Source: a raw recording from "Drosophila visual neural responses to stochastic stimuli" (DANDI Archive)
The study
The authors alter ion channel expression in single neuron types of the fly's motion-detection circuit and ask how the timing of their signals relates to the speed tuning of the direction-selective cells T4 (light edges) and T5 (dark edges).

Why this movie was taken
It is one of many recordings collected to measure responses of circuit neurons to visual stimuli. This is a control female (Mi1_GC6f, no manipulation listed); other files show Mi1 with the potassium channel slowpoke overexpressed. Mi1 neurons, excitatory medulla inputs to T4, are imaged in the optic lobe of the living fly by two-photon microscopy (930 nm excitation). They express GCaMP6f, brighter when calcium rises. One grey fluorescence panel; no structures are labelled. The clip is an excerpt (raw frames 7269-8048 of 10105) running 0 to 59.69 s, four raw frames averaged per movie frame (about 0.31 s, assuming 13 Hz; the series header says 3 Hz, taken to be an error). Lightly smoothed, fixed contrast, enlarged 2x. Stored frames appear already motion-corrected, so black margins and jumps may occur. Horizontal stripes or uniform flicker are probably stray stimulus light. Scale, orientation and the stimulus during the clip are not recorded; the clip was not chosen for its content and may be uneventful.

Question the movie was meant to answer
Does Mi1 calcium fluorescence change over time during a visual stimulation session in a control fly, and if so where and how fast?

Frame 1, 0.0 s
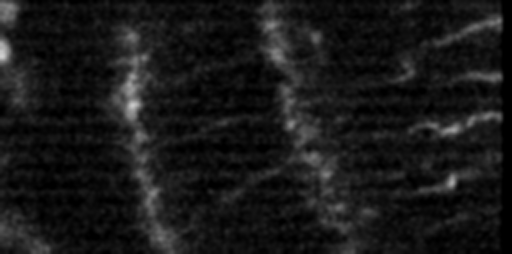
Mi1 neurons carry light-increment signals through the fly's ON motion pathway, one per medulla column. From other work, each has dendrites in layers M1 and M5 and sends an axon to M9-10 (PMC5991427). Light hyperpolarises L1, so less glutamate acts on inhibitory chloride channels; Mi1 then depolarises, calcium enters, probably through voltage-gated channels, and it releases acetylcholine onto T4 dendrites in M10 (PMC5435463). L1's synapse isn't the whole story: Mi1 still answers light when it alone loses the glutamate receptor GluCl-alpha, and GABA receptors also shape its response (PMC6845231). T4 compares this input with differently timed inputs, so the time course of Mi1 helps set speed tuning. Potassium channels such as slowpoke could reshape that time course; this fly is an unmanipulated control.

Here the GCaMP6f signal is concentrated in two beaded bands, probably two arbor layers in which branches from many columns lie side by side. Thin oblique neurites run between them, as expected of Mi1 axons crossing the layers, and brighter single processes lie beyond the second band. The compact bright bodies at the opposite edge could be somata or cut neurites. Without a recorded orientation, I can't assign the layers.

Both bands show moderate, patchy fluorescence, the first strongest in a short stretch. One frame can't separate active columns from denser arbors or higher indicator expression, so this is a baseline, and activity must be judged from change at fixed places.

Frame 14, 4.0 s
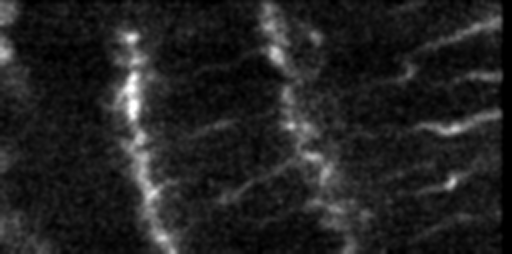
Mi1 arbors in the first band undergo a fast, shared calcium rise, about doubling their signal between 3.4 and 4.0 s. Before that they waver at a low level, brightening by 1.2 s, fading by 1.8 s and recovering briefly near 3.1 s. The rise spans the whole visible band, as expected if many neighbouring columns depolarise together; its absolute size is greatest in the stretch already brightest at baseline, where arbors are probably densest. The second band rises less, by about 1.7-fold, and the zigzag process beyond it by about 1.4-fold, so the change is not one uniform gain in brightness. The bodies at the opposite edge also begin to brighten but are still no brighter than at 1.2 s; if they are Mi1 somata, their calcium may simply climb more slowly than that in the arbors.

Fine horizontal stripes, probably stray screen light, are present up to 3.1 s and gone by 3.4 s, just before the rise. The screen may therefore have changed, and a visual drive reaching Mi1 partly through L1 could produce the response, but the stimulus is unknown. Beads and neurites look crisper at 4.0 s, so a small focus change may add to a probable calcium rise.

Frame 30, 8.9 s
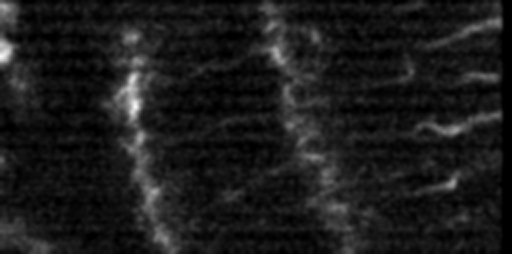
Mi1 arbors in the first band hold raised calcium for about 4 s, then lose some 40% of their signal within 0.9 s. The band dips modestly around 4.9-5.5 s, recovers, and is strongest at 8.0 s, so calcium builds during the plateau instead of fading after its onset. By 8.9 s it has dimmed along its whole length, and the second band is weaker too. The bright body at the opposite edge, which also brightened during the plateau, has lost only about a fifth, which argues against a general loss of signal and fits a compartment with slower calcium changes.

Fine stripes return at 8.3 s while the band is still bright, and the fall follows within about 0.6 s. They had been absent throughout the plateau, so a screen change probably preceded the loss of drive. Mi1 would then stop admitting calcium, perhaps as L1 releases more glutamate, while pumps clear the rest; GCaMP6f decays fast enough to follow this. The fall remains after allowing for the background in each image row, so stripes alone don't explain it. Some crossing neurites and processes beyond the second band fade as well, as Mi1 processes should if calcium falls throughout the cell, though a small focus shift may contribute.

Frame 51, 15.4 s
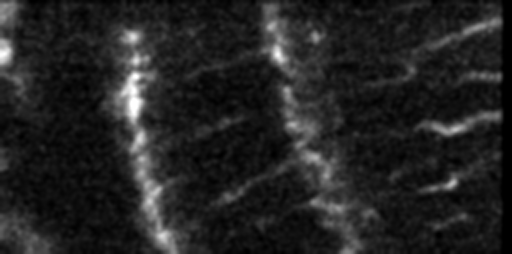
Mi1 arbors in the first band finish losing calcium and then switch back to the raised state at 13.5 s. After the quick drop at 8.9 s the band declines more slowly, reaching its minimum near 12.6 s. GCaMP6f usually decays in under a second, so this tail probably reflects slow calcium clearance or residual, weakening drive rather than indicator lag alone. The recovery is faster: between 13.2 and 13.5 s the signal rises by nearly half along the band, and the second band gains too. The fine stripes that filled the low phase disappear at the same moment, as they did before the rise at 4.0 s, so a change on the screen probably restored the drive.

Calcium then climbs unevenly. A dip at 14.2 s, when the background is darkest, interrupts it in both bands, and the first band is strongest at 15.4 s. Mi1 answers a plain light step with an early peak that decays to a plateau within 2 s (PMC6845231); this gradual build-up looks different, so the drive may be fluctuating. The bright body at the opposite edge is dimmest at 14.2 s and recovers by 15.4 s, well after the arbors began to rise, as expected of a soma with slower calcium. A focus change may still add to the 15.4 s peak.

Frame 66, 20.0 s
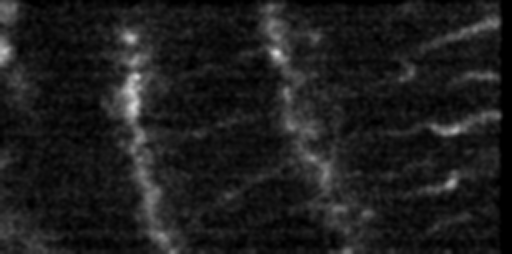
Mi1 arbors in the first band keep raised calcium until 18.5 s, about 5 s after the rise at 13.5 s, and then lose it over about 1.5 s. The band dips at 17.8 s but recovers fully by 18.5 s, weakens by 19.1 s and at 20.0 s has lost about 40% of its 18.5 s level along its whole length, so many columns are probably affected together. This first part of the fall is somewhat slower than the drop at 8.9 s and fits drive being withdrawn, perhaps as L1 releases more glutamate, with GCaMP6f following the clearance.

Fine stripes return at 18.2-18.5 s while the band is still bright, just as they preceded the fall at 8.9 s. A change on the screen probably comes first and the calcium loss follows, rather than stray light causing the dimming. The second band falls a little less, by about a third, and the zigzag process beyond it by less than a fifth, so a uniform signal loss is unlikely. The bright body at the opposite edge and the crossing neurites fade too. They probably belong to the same Mi1 cells, so their loss can be calcium as well, although a focus shift may contribute. Two falls don't establish a stimulus rhythm.

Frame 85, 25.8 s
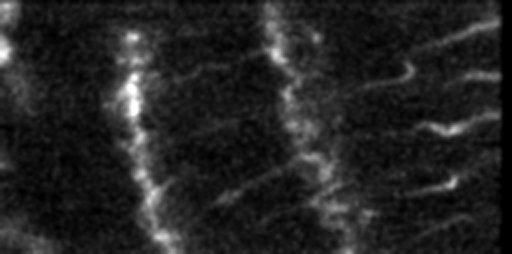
Mi1 arbors in the first band stay at low calcium for about 3 s and then switch back abruptly at 23.4 s. The band is lowest at 21.2 s, recovers partly at 21.8 s and is low again by 22.5-23.1 s. Between 23.1 and 23.4 s its signal rises by more than half along the whole length, and by 24.0 s it has about doubled. Many columns probably depolarise together, with continued drive rather than slow indicator decay sustaining the raised state. Calcium then dips near 24.3 s before building to 25.8 s, so the plateau is not flat.

Marked rises have now come near 4, 13.5 and 23.5 s, hinting at a cycle of roughly 10 s. At each one the fine stripes vanish just before or as the band brightens, so the cycle probably follows a change on the screen, although what was shown is unknown.

The second band rises less, and most processes beyond it change modestly. The bright body at the opposite edge is still dim at 24.6 s and bright only by 25.8 s, lagging the arbors by more than a second, as it did after 13.5 s. Slow somatic calcium would explain that; a focus shift is a less likely cause because the delay recurs, though sharper neurites at 25.8 s suggest focus adds something.

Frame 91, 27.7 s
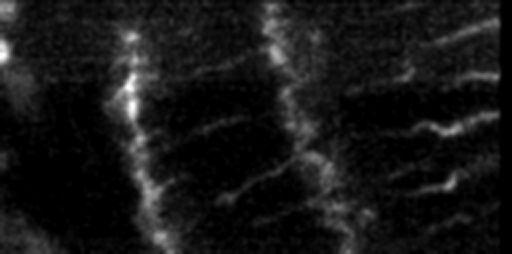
Mi1 arbors in the first band remain in the raised-calcium state, interrupted by two brief dips. The band is strongest around 26.2-26.8 s, loses about a quarter at 27.1 s, returns almost to its peak at 27.4 s and dips by a similar amount at 27.7 s. The full rebound between the dips, and the absence of the fine stripes that came before the falls near 9 and 19 s, argue against drive having been withdrawn. The raised state has lasted about 4 s since 23.4 s.

Both dips come when the stray-light background is dark, in broad zones at 27.1 and 27.7 s rather than fine stripes. They persist after the local background is subtracted, and the zigzag process loses only about a tenth, so a simple offset is not enough. If that background is screen light, brief dimming may reduce calcium entry into Mi1 within one movie frame, as its ON preference would predict. Small focus changes can't be excluded: the second band weakens and the hooked process fades at 27.7 s, while the crossing neurites and bright body at the opposite edge stay clear. The dips are too short to show that L1's inhibition has returned.

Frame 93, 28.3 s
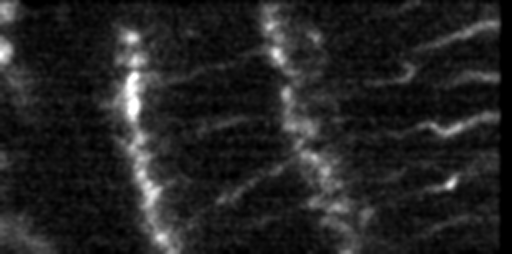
Mi1 arbors in the first band are still in the raised-calcium state. The band stays moderate at 28.0 s, then gains about a quarter along its length by 28.3 s, back to its earlier peak. The plateau that began at 23.4 s has therefore lasted almost 5 s, much like the two before it. Drive to many columns probably persists, and renewed calcium entry is possible, since GCaMP6f can rise within 0.3 s.

The rebound comes as the broad dark zones fade and the background lifts. It persists after local background is subtracted, so a change in drive with the screen light remains a reasonable guess. However, the hooked process, second band and bright body at the opposite edge also gain, and some crossing neurites change shape, so a small focus shift or shared brightness change may contribute. The zigzag process gains by only about a tenth, which argues against one uniform increase. Fine stripes begin again at 28.3 s while the band is at its peak; before the falls near 9 and 19 s they appeared in just this way, so the raised state may be about to end, though calcium has not yet fallen.

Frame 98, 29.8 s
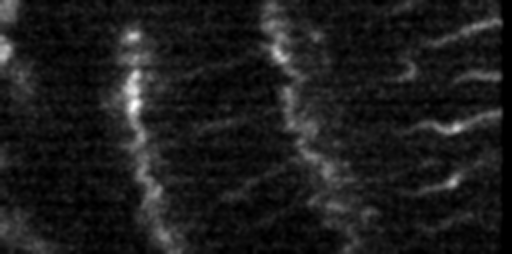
Mi1 arbors in the first band now appear to lose calcium in a sustained way, ending a raised state that lasted about 5 s. The brightest stretch holds through 28.6 s while the rest of the band begins to weaken. By 29.2 s the whole length is dimmer, and it stays low through 29.8 s without the rebound seen at 28.3 s. A fall over roughly 1 s fits drive being withdrawn from many columns, perhaps as L1's glutamatergic inhibition returns, with clearance and GCaMP6f decay setting part of the lag.

Falls near 8.9, 19 and 29 s now match the rises near 4, 14 and 24 s, strengthening the guess of a roughly 10 s cycle, about half of it high. The stimulus remains unknown.

The second band fades less, and the zigzag process beyond it stays bright, so uniform signal loss is unlikely. However, the bright body at the opposite edge and the crossing neurites also dim, so a focus shift may exaggerate the fall.

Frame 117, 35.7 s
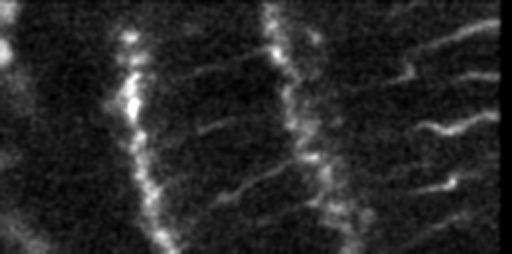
Mi1 arbors in the first band complete their calcium fall, stay low for about 3 s, and then recover in two steps. The band keeps dimming past 29.8 s and is low from 30.2 to 33.2 s; a small gain near 32.6 s is lost again by 33.2 s. Its signal then rises by about half between 33.2 and 33.5 s, wavers until 34.5 s, brightens again at 34.8-35.1 s and is strongest at 35.7 s. The small wavers in the low phase give no sign of gradually lifting inhibition. Drive seems to return suddenly at 33.5 s, and calcium then builds over about 2 s.

The fine stripes vanish at 33.5 s, as they did at the earlier rises, so a screen change probably marks this one too. A main rise near 34 s is what those near 4, 13.5 and 23.5 s predicted, so the roughly 10 s cycle is better supported.

At 34.8 s the band is already bright while the upper crossing neurites remain faint, which favours calcium over refocusing, although the background lifts too. The bright body at the opposite edge is still dim at 33.8 s and recovers by 34.8-35.7 s, again later than the arbors. The second band and crossing neurites also clear by 35.7 s, so focus may add to the final gain.

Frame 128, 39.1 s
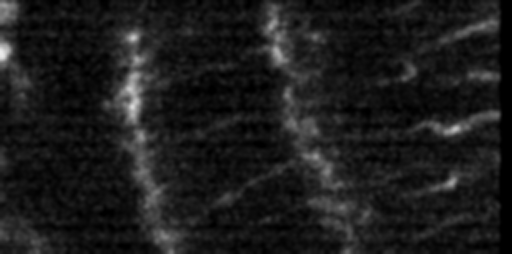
Mi1 arbors in the first band hold high calcium until 38.2 s, nearly 5 s after the rise that began at 33.5 s, then lose much of it. The band peaks at 37.8 s, weakens by 38.5 s and is much dimmer along its whole length by 39.1 s. This fourth fall comes when those near 8.9, 19 and 29 s predicted, so a roughly 10 s cycle is now well supported, though its cause is unrecorded.

The shape of the raised state is informative. In other work, Mi1 answers a 5 s light step with a peak that decays to a sustained plateau within 2 s (PMC6845231). A lasting plateau is therefore expected from a step, but here calcium builds over the first 2-3 s and is highest near the end. Repeated or irregular light changes whose calcium pulses merge at this frame rate would fit better than one steady step.

Fine stripes return at 38.2 s, before most of the fall, so a screen change probably again precedes the loss of drive. At 36.3 s the background darkens while the band stays bright, so stray light alone doesn't set its brightness. The zigzag process falls much less than the band, which favours calcium loss; the crossing neurites and second band also fade, as parts of the same cells or through a focus shift.

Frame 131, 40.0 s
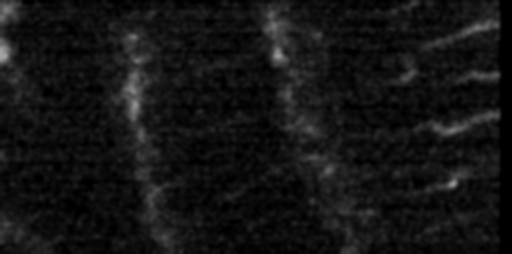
Mi1 arbors in the first band continue to lose calcium, so the fall that began near 38 s extends past 1.5 s. The band dims further by 39.4 s and changes little at 39.7 s, as expected when GCaMP6f decay and calcium clearance follow the withdrawal of drive from many columns. Its usual brightest stretch persists as a dim remnant, which could be resting calcium or simply denser arbors.

The last step, at 40.0 s, is weaker evidence for calcium. The first band loses a little over a quarter from 39.7 s, but the second band loses about as much, the zigzag process more than a fifth and the bright body at the opposite edge about an eighth. The crossing neurites fade as well. A shared dimming, through focus or detection, probably adds to any calcium loss there, so the 40.0 s level shouldn't be taken as the true floor.

Stripes are strongest at 39.4 s and weaker by 40.0 s while the band dims further, so stripe strength in a given frame doesn't set the band's brightness. Their presence throughout this fall still fits a screen state that provides Mi1 with little drive.

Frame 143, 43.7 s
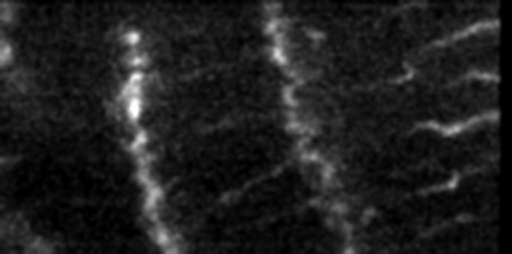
Mi1 arbors in the first band stay at low calcium for about 4 s, then appear to switch to high calcium within roughly 0.6 s. Between 40.0 and 43.1 s the band only wavers, with no sustained recovery, and by 43.7 s it is bright along its whole visible length. Many columns probably depolarise almost together, perhaps as a light increment relieves L1's glutamatergic inhibition and calcium channels open, a rise GCaMP6f can follow. This fifth rise comes when the roughly 10 s cycle predicted, unlike the two-step recovery near 34 s.

Strong stripes at 43.1 s probably exaggerate the low just before the jump, so 42.5 s is the fairer comparison: the lower crossing neurite and zigzag process were already clear then, yet the band was much dimmer than at 43.7 s. The second band gains less, and the bright body at the opposite edge is no brighter than at 40.0 s, which favours calcium in the first-band arbors over a uniform signal increase. Its beads also sharpen, so focus may add to the gain.

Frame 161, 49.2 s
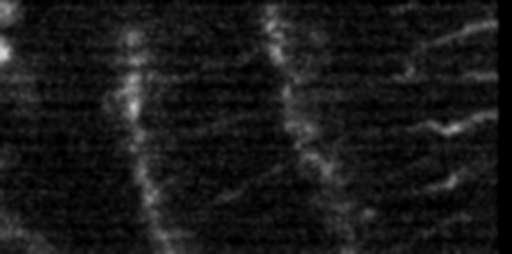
Mi1 arbors in the first band appear to hold high calcium for about 4.5 s after the rise near 43.5 s, then lose much of it between 48.3 and 49.2 s. This fifth fall comes when the roughly 10 s cycle predicted. Its speed along the whole band suggests that many columns lose drive almost together, perhaps as L1's glutamatergic inhibition returns, while clearance lowers calcium and GCaMP6f follows.

Stripes are already present at 48.3 s while the band is still bright, so they don't by themselves explain the dimming. The bright body at the opposite edge is brighter at 49.2 s than at 43.7 s, which argues against uniform signal loss, but the crossing neurites and hooked process fade, so a focus shift may exaggerate the fall.

The band also dims at 46.5 s and recovers by 47.4 s. A short lapse in drive is possible, but the background darkens and the second band and crossing neurites weaken too, so this dip is poor evidence for a separate calcium event.

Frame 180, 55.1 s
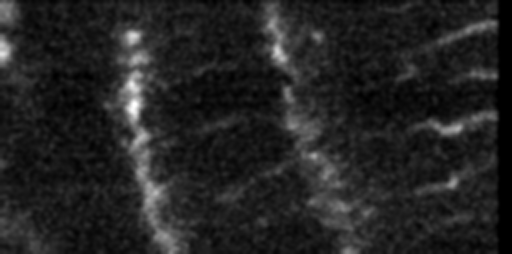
Mi1 arbors in the first band stay at low calcium for roughly 3 s, then return to the high state for the sixth time. The band wavers through 51.1 s, is faintest at 52.3 s, partly recovers by 53.2 s, and is bright along its length at 54.2 and 55.1 s. This matches the roughly 10 s cycle, with many columns probably depolarising together as L1's glutamatergic inhibition lifts.

The 52.3 s minimum is exaggerated: the second band, the zigzag process and the background dim too, so part of the first recovery step may not be calcium. The fairer comparison is 51.1 with 54.2 s, when the zigzag process is similar but the first band is much brighter, although sharper beads suggest focus adds something.

The second band again gains less. Mi1 neurons signal largely by graded voltage, which should reach both arbor layers, so the difference may lie in calcium-channel density, local synaptic input or arbor sampling; this movie can't separate these.

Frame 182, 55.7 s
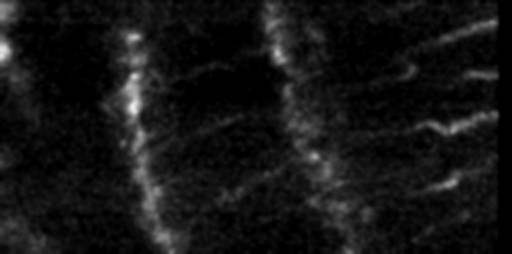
Mi1 arbors in the first band remain in the raised-calcium state that began near 54 s, but their signal dips briefly. The band strengthens at 55.4 s although the background is already falling, so calcium is still high then. By 55.7 s it is about a quarter dimmer along its length, and the second band dims by a similar fraction. The background has darkened further, but the loss remains after the local background is subtracted, so a lower light offset doesn't account for it.

The zigzag process hardly changes and the bright body at the opposite edge loses about a tenth, so a uniform dimming is unlikely too. If the background is partly screen light, a momentary darkening may have reduced Mi1 drive and calcium entry; similar dips accompanied dark backgrounds at 27.1 and 27.7 s and reversed. The hooked process and upper crossing neurites look clearer only because the background is darker; their own signal also drops, so they aren't good evidence for a focus shift. The raised state is only about 1.5-2 s old and no fine stripes have returned, so this is too little to conclude that the drive has been withdrawn.

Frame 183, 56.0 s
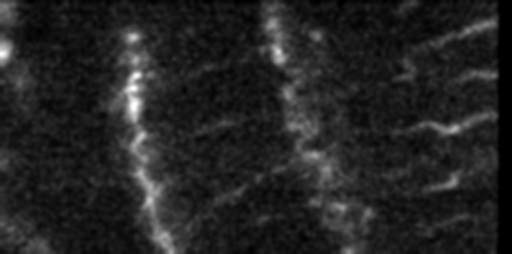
Mi1 arbors in the first band are still in the raised-calcium state that began near 54 s. By 56.0 s the band has regained about half of what it lost at 55.7 s, along its whole length and no more in its usual strongest stretch than elsewhere. The earlier dip therefore looks like a brief lapse in drive rather than the end of the state, which is only about 2 s old, well short of the 4-5 s in earlier cycles.

The background lifts with the rebound, as it darkened with the dip. Because the gain remains when the local background is subtracted and the zigzag process and bright body at the opposite edge do not gain, a renewed calcium entry is possible, perhaps driven by returning screen light. One step can't prove it. The band also resolves into a thinner, kinked line of distinct beads while a faint bead beside it disappears, so the imaged plane has probably shifted slightly across the arbors, and that may change how much of them is sampled.

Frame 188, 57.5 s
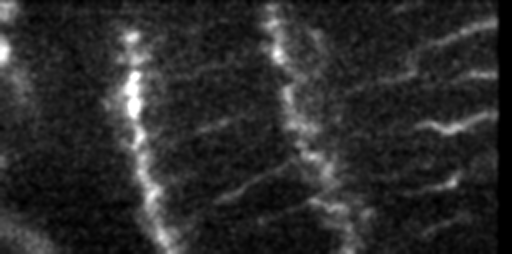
Mi1 arbors in the first band hold and further build high calcium through this interval, so the sixth raised state is now about 3.5 s old and still within the usual 4-5 s. At 56.3 s the band brightens by about a quarter although the background darkens, which favours continued drive over stray light.

The band is stronger still at 56.9 s and reaches its highest level of this state at 57.5 s. The gain is shared: the rest of the band rises at least as much as the usual brightest stretch, part of which is near the top of the display range. Many columns therefore probably rise together. Calcium climbing this late repeats the earlier plateaus and again differs from a light-step response that peaks at once and decays. The second band and several neurites also sharpen by 57.5 s, so focus may add something, while the bright body at the opposite edge changes little.

As the plane shifts, single neurites can be followed further: one crossing neurite nearly reaches the first band at 57.2 s, and at 57.5 s a faint process links the hooked one toward the second band. Mi1 processes therefore probably continue past the second band, which need not be their terminal layer.

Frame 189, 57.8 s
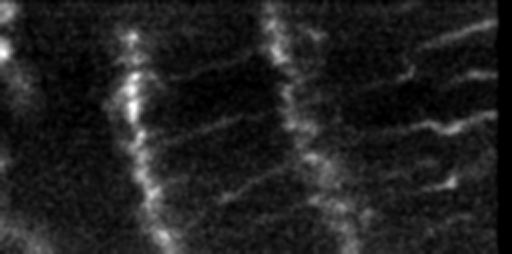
Mi1 arbors in the first band dim by about a fifth in this single step, which doesn't establish that the sixth raised state is ending. The brightest stretch and the rest of the band weaken to a similar degree, the second band does so too, and the background darkens. The state is over 4 s old, so drive could be about to fall, but similar dips at 27.7 and 55.7 s reversed, and the fine stripes that came before every earlier fall have not yet appeared.

Unlike those two dips, this one also takes more than a tenth from the zigzag process and nearly as much from the bright body at the opposite edge, so part of it is a shared dimming. A focus shift probably contributes: the two upper crossing neurites now run almost continuously between the bands, the zigzag process can be followed back toward the second band, and the link from the hooked process fades. Fine side branches also emerge beside the brightest stretch, as expected of Mi1 arbors spreading within a layer. The neurites stand out partly because the background is darker, so their clarity reflects the imaging, not more calcium.

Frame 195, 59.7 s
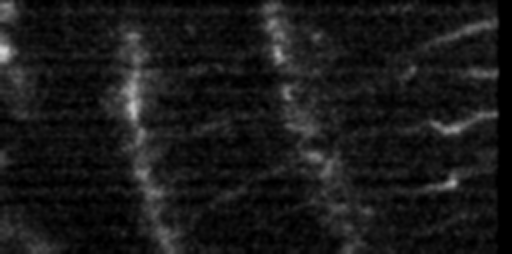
Mi1 arbors in the first band lose calcium for the sixth time, ending a raised state of about 4.5-5 s. The band brightens again at 58.2 s and its strongest stretch holds at 58.5 s. The whole band then weakens by 58.8-59.1 s, wavers at 59.4 s and is lowest at 59.7 s. Such a shared fall over about 1.2 s fits many columns losing drive together, perhaps partly as L1's glutamatergic inhibition returns, with clearance and GCaMP6f decay shaping the tail.

Fine stripes return at 58.2-58.5 s while the strongest stretch is still bright. They have now preceded all six falls and disappeared just before or at all six rises, so the calcium cycle is probably locked to a switch on the screen. What the two screen states were is not recorded. The band loses about half of its 58.2 s signal, the zigzag process about a fifth and the bright body at the opposite edge even less, so uniform signal loss is not enough. The second band and crossing neurites fade too; they may lose calcium with the arbors, though focus may exaggerate the drop.

Six rises and falls now support a cycle of about 10 s, about half of it high, clearest in the first band.

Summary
Mi1 neurons carry light-increment signals across the medulla to T4. From other work, light hyperpolarises L1, its glutamatergic inhibition of Mi1 falls, and Mi1 depolarises, admits calcium and releases acetylcholine; GABAergic and parallel inputs contribute, since Mi1 still responds without its own GluCl-alpha (PMC6845231). Here GCaMP6f marks two arbor bands, probably separate layers shared by many columns, with neurites crossing between them.

Arbors in the first band alternated between low and high calcium along most of their length. Rises began near 3.5, 13.5, 23.5, 33.5, 43.5 and 53.5 s; falls began near 8.5, 18.5, 28.5, 38, 48.5 and 58.5 s. The cycle is about 10 s, half of it high. Much of each rise came within 0.3-0.7 s, but calcium usually kept building for 2-3 s; the rises from 33.5 and 53.5 s were halting. Each fall took most of its course in 1-2 s, with a slower tail after the first. The bodies at the edge followed the same cycle but brightened about 1 s later than the first band, as slow somatic calcium would. Fine stripes filled every low phase and vanished in every high one, so the cycle is probably locked to a two-state screen stimulus whose content is unknown.

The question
Yes, fluorescence changes, most in the first band, where the high level is about 1.9 times the low, against 1.5 in the second band and 1.2 in the zigzag process beyond it. Examples are the low frame at 42.5 s and the high frames at 25.8 and 55.1 s. The fastest convincing rise is near 43.5 s, almost threefold within 0.6 s, though stripes may deepen its starting low. The cycle survives subtraction of the local background and residual image motion is small, so focus and stray light can distort single frames but not create six regular repeats. Another control fly shows a similar, less regular 10 s alternation; in a third it is weak. Averaging over 0.31 s hides faster kinetics, and without the stimulus record neither latency nor the visual cause is established.

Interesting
1. First-band arbors change more than second-band arbors. Calcium channels, local inputs or resting indicator signal could differ between layers of the same neuron. I am fairly sure of the difference, much less of the cause. Test: identify the layers, label single Mi1 cells with a calcium-insensitive red marker, and compare calcium with voltage imaging in each layer.

2. Calcium builds during the 5 s plateau, whereas Mi1 answers a light step with a peak that decays to a plateau within 2 s (PMC6845231). In the high phases the background also fluctuates about twice as much, and the band tends to follow it within 0.3 s, as in the dips at 27.1 and 55.7 s. Irregular flicker that keeps renewing the ON response would explain both, but so might shared brightness changes, because the zigzag process shows a weaker version. My confidence is moderate to low. Test: align faster imaging with the stimulus record, compare steps with flicker, and repeat with slowpoke overexpression.

3. Stripes return before all six falls and disappear just before or at all six rises. I am fairly sure they mark a stimulus switch, but not what the screen showed: in another control fly the stripes accompany the high phase instead. Test: correlate stripe strength in cell-free pixels with the stimulus log in each fly, and repeat with the screen hidden from the eye.

